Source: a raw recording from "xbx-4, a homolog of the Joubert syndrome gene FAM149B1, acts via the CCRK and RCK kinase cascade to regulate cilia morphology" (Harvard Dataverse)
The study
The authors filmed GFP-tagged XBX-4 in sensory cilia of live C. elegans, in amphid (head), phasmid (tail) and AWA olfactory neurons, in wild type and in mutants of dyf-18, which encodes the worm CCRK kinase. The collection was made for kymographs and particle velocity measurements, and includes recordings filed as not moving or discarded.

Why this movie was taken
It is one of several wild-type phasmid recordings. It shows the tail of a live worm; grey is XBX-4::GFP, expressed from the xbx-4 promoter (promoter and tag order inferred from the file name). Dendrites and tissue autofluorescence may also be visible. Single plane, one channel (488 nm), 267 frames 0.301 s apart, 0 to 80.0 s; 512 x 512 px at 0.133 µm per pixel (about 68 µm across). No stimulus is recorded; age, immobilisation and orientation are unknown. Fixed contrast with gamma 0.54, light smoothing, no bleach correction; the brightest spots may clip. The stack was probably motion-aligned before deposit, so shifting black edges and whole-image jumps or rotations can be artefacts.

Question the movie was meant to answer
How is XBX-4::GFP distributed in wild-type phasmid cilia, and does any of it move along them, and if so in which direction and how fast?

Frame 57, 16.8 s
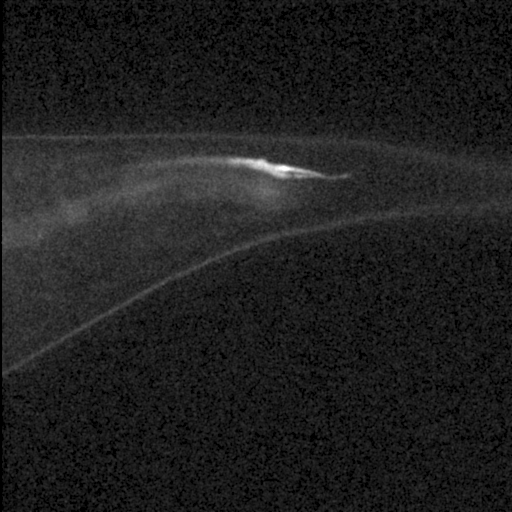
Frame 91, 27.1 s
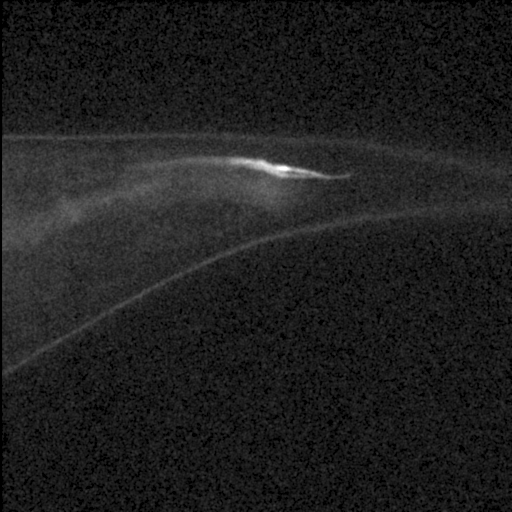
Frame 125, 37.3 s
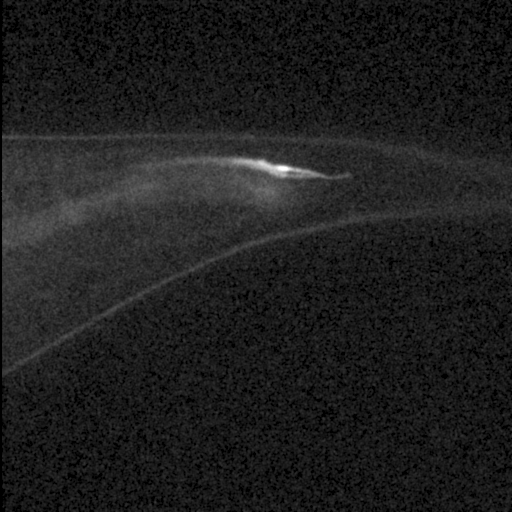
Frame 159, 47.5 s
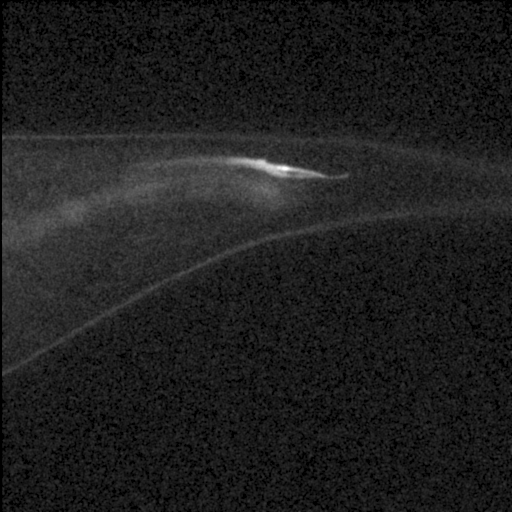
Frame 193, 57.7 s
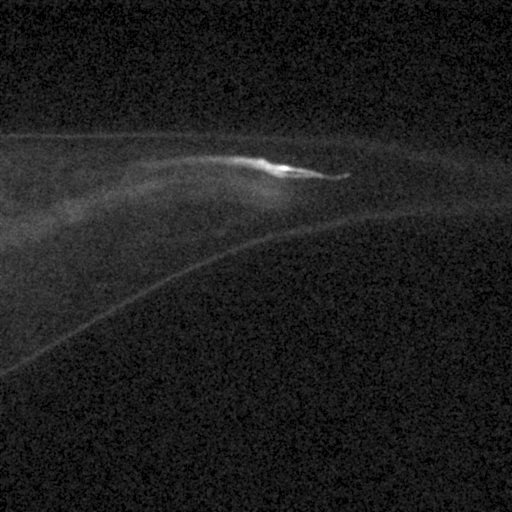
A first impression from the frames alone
A small fraction of XBX-4::GFP moves outward over a large resident pool. The notes follow three pulses from base toward the convergence, leaving at about 14.8 s (dimmer strand, about 0.5 µm/s), 26.2 s and 40.0 s (brighter strand, about 1 µm/s). Weaker fluctuations travel outward at about 0.6 to 0.7 µm/s, also when focus jumps and twitches are left out. The moving part is perhaps 5% of the strand signal, and the contact sheets alone are too sparse to show it. Direction and speed fit known anterograde IFT, so XBX-4 probably rides trains, although no motor is labelled. The evidence was weakest in the dimmer strand.

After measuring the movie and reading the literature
Some XBX-4 drifts outward along tail cilia
In this worm's tail, a small part of the XBX-4 signal in one of two ciliary strands travels from base towards tip at just under one micrometre per second, which would fit the cilium's known transport system, although no transport protein was labelled to prove it.

Phasmid cilia of this worm contain XBX-4::GFP along their length, brightest at the base. The question is whether any of it travels.

In one of the two strands, some does. After undoing the display gamma and registering on the cilium, the brighter strand shows streaks slanting from base to tip. Its correlation lag rises evenly, 0.6 s at 0.53 um to 1.5 s at 1.33 um, and the best speed is 0.79 um/s (p=0.016). The strength depends on treatment: p=0.03-0.04 in a fixed-window test with jumps masked, 0.09 with all frames, and 0.06 in a whole-path test. The dimmer strand is not directional (p=0.26-0.51), nor is the part beyond the convergence. Dendrite and background show no bias.

Two of three pulses hold up. Those at about 14 s (dim strand, 0.5 um/s) and 40 s (bright strand, 0.9 um/s) exceed the best event of all 60 surrogates; the one at 26 s does not match in time or speed (p=0.05). Inward events up to 9.7% also occur, so smaller pulses should not be trusted. The travelling signal is about 2.4% rms with pulses near 12%: 'about 5%' is a fair contrast, not a mobile fraction. Injected pulses of 5% at low frequency would be missed.

The movement repeats unevenly: 4 of 8 wild-type strands, in 3 of 4 wild-type movies including this one, and 3 of 4 dyf-18 strands in two movies, uncorrected for multiple tests. Movie 226 is not significant; dyf-18 190 is marginal and leaned inward in the fixed window. Twitches and alignment slips act at zero lag and do not explain a lag that grows with distance. The movie is a single plane without projection, and the filters treat both directions alike.

Anterograde IFT is the natural explanation: direction and speed fit kinesin-2 (general knowledge), and OCR-2 in the same cilia is mostly diffusing with under 20% moved by IFT. This is inference. The necessary tests, an IFT marker in a second colour and motor mutants, cannot be run on this dataset.

It is not new. The dataset record states that XBX-4::GFP movement in phasmid cilia was filmed and particle velocities quantified in wild type and dyf-18. The paper could not be opened, so direction and speeds could not be compared. Slower movement in dyf-18 is only a lead from two worms.

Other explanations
1. Registration error or body twitches. For: jumps and about 0.3 px residual shifts. Against: these act at zero lag, while the lag here grows with distance; masking jump frames lowers p from 0.09 to 0.03; dendrite negative. 6%.
2. Focus tilt sweeping along the cilium. Could give slopes; not tested directly (single plane). Against: base-to-tip bias in worms lying in different orientations and discrete streaks in 195 and 158. 5%.
3. Noise picked as pulses. Likely for the 26.2 s pulse; unlikely for the 14 s and 40 s pulses (0 of 60 surrogates), though inward events up to 9.7% occur. For the ensemble result about 4%.
4. Diffusion of a soluble pool from the base. Would not give a constant-speed ridge; may explain the large background.
5. Cross-talk between strands about 6 px apart: the 14 s pulse appears weakly in the bright strand (14.7 s, 7.5%, p=0.53), so its strand is uncertain.
6. Processing. The movie is single-plane with no projection. Smoothing is within frames and cannot create travel. Baseline division and common-mode subtraction add a negative zero-lag band but treat both directions alike; keeping the common mode gives p=0.049 for the bright strand. The deposited alignment could add jumps, not an even lag.

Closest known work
Nearest source: PMC8692433 (tried, not open), known through its record (read): same protein, cilia and measurement. Nearest papers opened: PMC9300729 (opened by passages): OCR-2 in phasmid cilia, mostly diffusion and under 20% by IFT; same picture of a small transported part over a larger pool, but a membrane channel and single-molecule tracking. PMC11043347 (opened by passages): IFT motors, dynein and tubulin entering phasmid cilia, kinesin-II rising from about 0.1 to 0.35 um/s across the transition zone and faster beyond; same cilia and direction, different proteins. PMC9391949 (opened by passages): XBX-4 regulates DYF-18; no XBX-4 movement in those passages. PMC13126320 (opened, first 12,000 characters): xbx-4 behaviour, no transport. PMC13428341 (opened by passages): RIC-8 localisation depends on IFT; no XBX-4 found. PMC3555962 (abstract only): kinesin-II and OSM-3 together in the middle segment, OSM-3 faster distally. Left as new: nothing beyond an independent check of this one movie.

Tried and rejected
First crop and its views missed the cilia, discarded. First registration call failed on a software argument. Whole-path averaging gave no significant result in any strand (bright strand p=0.06; dim 0.85; distal 0.64). Halves of the bright strand were not significant alone (p=0.08, 0.10). Distal segment: no outward bias; it is dim, so transport is not excluded. The masks differ between tests (75 frames in a check, 39 in checks). A familywise test for inward events was not computed; the zero printed for it in a check is a placeholder. Chunk counts in a check are biased towards outward and are not used as evidence. The dyf-18 190 strands leaned inward in the fixed window (z=-1.3, -0.8) and its dendrite gave z=-2.5, in an animal that bends, so movie 190 is weak evidence; only its first 260 of 578 frames were used.

